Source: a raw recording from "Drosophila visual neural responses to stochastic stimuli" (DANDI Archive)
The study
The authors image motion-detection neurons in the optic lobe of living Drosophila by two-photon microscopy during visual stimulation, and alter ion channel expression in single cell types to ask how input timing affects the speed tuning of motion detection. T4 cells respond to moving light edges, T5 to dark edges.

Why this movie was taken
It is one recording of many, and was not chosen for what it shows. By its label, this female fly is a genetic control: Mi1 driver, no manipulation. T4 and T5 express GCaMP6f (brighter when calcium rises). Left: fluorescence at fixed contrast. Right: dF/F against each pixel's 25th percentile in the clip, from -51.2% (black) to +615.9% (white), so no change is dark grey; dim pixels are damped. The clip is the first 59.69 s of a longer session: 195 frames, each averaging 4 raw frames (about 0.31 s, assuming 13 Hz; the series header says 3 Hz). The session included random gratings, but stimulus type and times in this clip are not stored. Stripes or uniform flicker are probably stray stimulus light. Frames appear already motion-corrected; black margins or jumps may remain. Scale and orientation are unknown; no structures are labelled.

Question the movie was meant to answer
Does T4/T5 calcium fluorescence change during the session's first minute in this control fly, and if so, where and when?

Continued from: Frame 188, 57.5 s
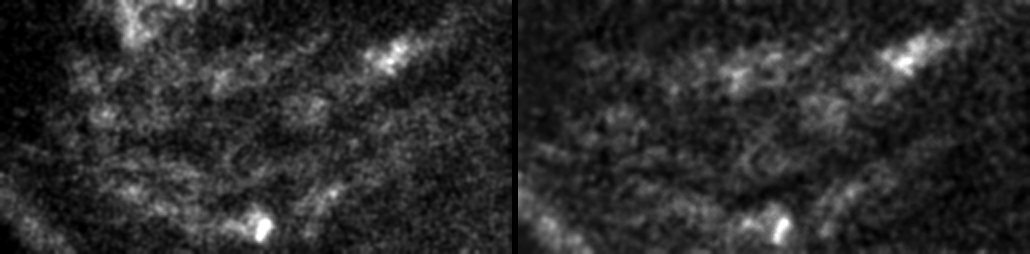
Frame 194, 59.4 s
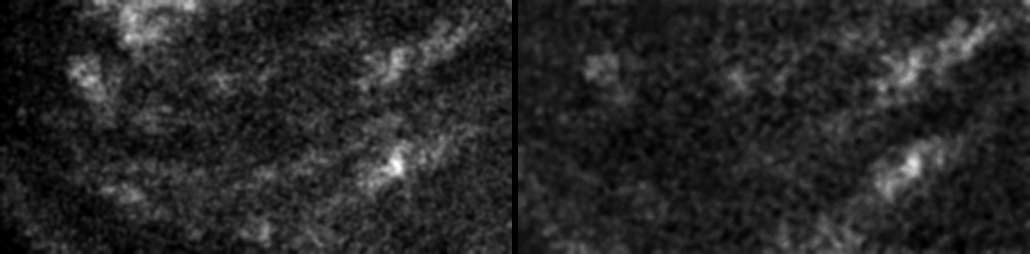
T4/T5 in the fifth bout pass calcium outward, away from the resting patch, but more slowly than in the strongest earlier waves. In the lower strip, a weak segment beyond the compact spot lengthens outward by 57.8 s, brightens along its length at 58.2 s, and by 58.5 s is strongest near its outer end. The compact spot fades by 59.1 s while that outer group stays active. The upper strip's bright core stays in place and weakens, as neurites farther out join it from 58.2 s. This favours an edge moving in the first bout's direction, perhaps a slow one. The persistent groups could instead reflect several edges or sustained local drive.

The corner band fades by 58.8 s, so its input has probably passed. A group beside the resting patch is distinct at 59.4 s, but its altered fluorescence shape means a focal shift may contribute. Calcium is still raised in both strips at 59.4 s, so this bout has not ended.

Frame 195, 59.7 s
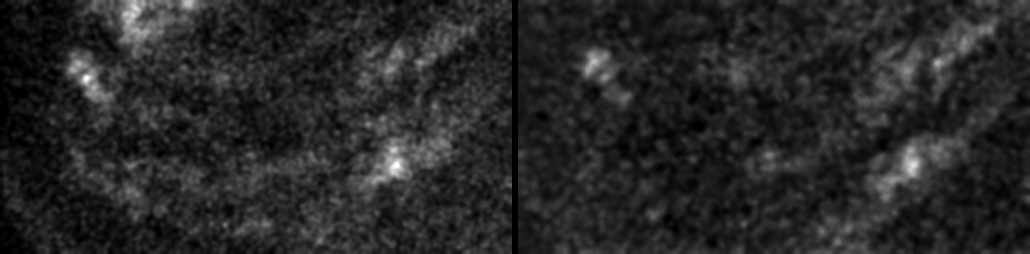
T4/T5 are still in the fifth bout when the clip ends, with calcium falling in part of the upper strip and rising in a separate group. The upper strip's inner core dims to diffuse signal by 59.7 s, while neurites farther out, including one compact spot, stay active. This fits an edge leaving the inner columns. The lower strip's outer group stays bright almost in place, so sustained drive or a slow edge remains possible there.

The group beside the resting patch brightens in both fluorescence and dF/F while the patch itself changes little. That makes a calcium rise more likely than my last note allowed, perhaps from another edge reaching those columns, though a focal change could still contribute. The layout of active sites remains very like the opening of the first bout, from 8 to 11 s, which suggests that the same stimulus has come round again.

Across the minute, T4/T5 calcium rose in five main bouts, three as stray stimulus light rose and two as it fell, with rest while it was steady. Moving bright and dark edges are the likeliest cause, but stimulus records are needed to confirm it.

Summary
T4 and T5 compare columnar inputs that differ in delay and sign, so they depolarise most when an ON (T4) or OFF (T5) edge crosses their columns in the preferred direction. Calcium then rises, and GCaMP6f reports it. In this fly, the cells rested at low calcium, apart from brief local rises at 4.9–5.5 and 54.5 s, and entered five bouts: about 8–14.5 s, 22–26.5 s, 32.6–36.3 s, 45.2–52.6 s with a lull near 49 s, and 56.9 s to the end. An even stray-light background, also present outside the tissue, rose during bouts one, three and five, fell during bouts two and four, and was steady in the quiet gaps. It rose and fell at similar times in three other control flies of the dataset. The bouts are therefore probably driven by bright edges, then dark edges, crossing the screen. Within bouts, calcium ran as local waves. In the lower strip, an outer layer carried outward waves at 11.4–12.9 and 23.7–25.2 s, and a thin layer just inside it carried return waves at 34.2–35.4 and 46.5–47.7 s. Occasional tissue or focal shifts make the finest detail uncertain.

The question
Yes, T4/T5 fluorescence changes clearly, and the movie shows where and when within the field. At 0.0 s no group stands above noise. At 12.6 s both strips respond, with a very bright lower spot; at 33.5 s several separate groups and the corner band are active; at 46.8 s strong clusters lie mid-field; at 59.7 s the outer strips and a group beside the resting patch remain raised. Quiet gaps at 16–21.5, 28–32 and 37–44 s set the baseline; the grey level differs between gaps because of stray light, not calcium. Anatomical location is only partly answered, because layers, T4 and T5 are not labelled. The stray light gives the probable timing and sign of the stimulus, but not its type, direction or speed. Speed tuning is not answered, and one control fly says nothing about manipulation.

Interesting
1. Two adjoining layers respond to opposite headings, whether the light rises or falls. Outward waves drove the outer layer four to five times as strongly as the thin layer; return waves drove the thin layer about three times (bright) to seven times (dark) as strongly. They are probably lobula plate layers with opposite preferred directions, each shared by T4 and T5 (PMC5582866). Confidence is high for the pairing of layer and heading, moderate for identity. Test: align calcium with stimulus records and co-label the layers.

2. The corner band responded in all three brightening episodes and in neither darkening one. It may hold T4 dendrites in medulla layer 10, across the chiasm from the lobula plate. Confidence is moderate. Test: image T4 and T5 with separate drivers and present ON and OFF edges.

3. One compact lower-strip site responded at 8–9, 12.6, 24.9, 33.5 and 57.5 s but hardly at 46–48 s, while the brightest resting patch changed little. The site lies in the outer layer and may contain strongly driven terminals; the patch may be cell bodies, or its high baseline may hide changes in dF/F. Confidence is high for recurrence, low for cause. Test: repeat identical edges with a calcium-independent red marker and a z-stack.

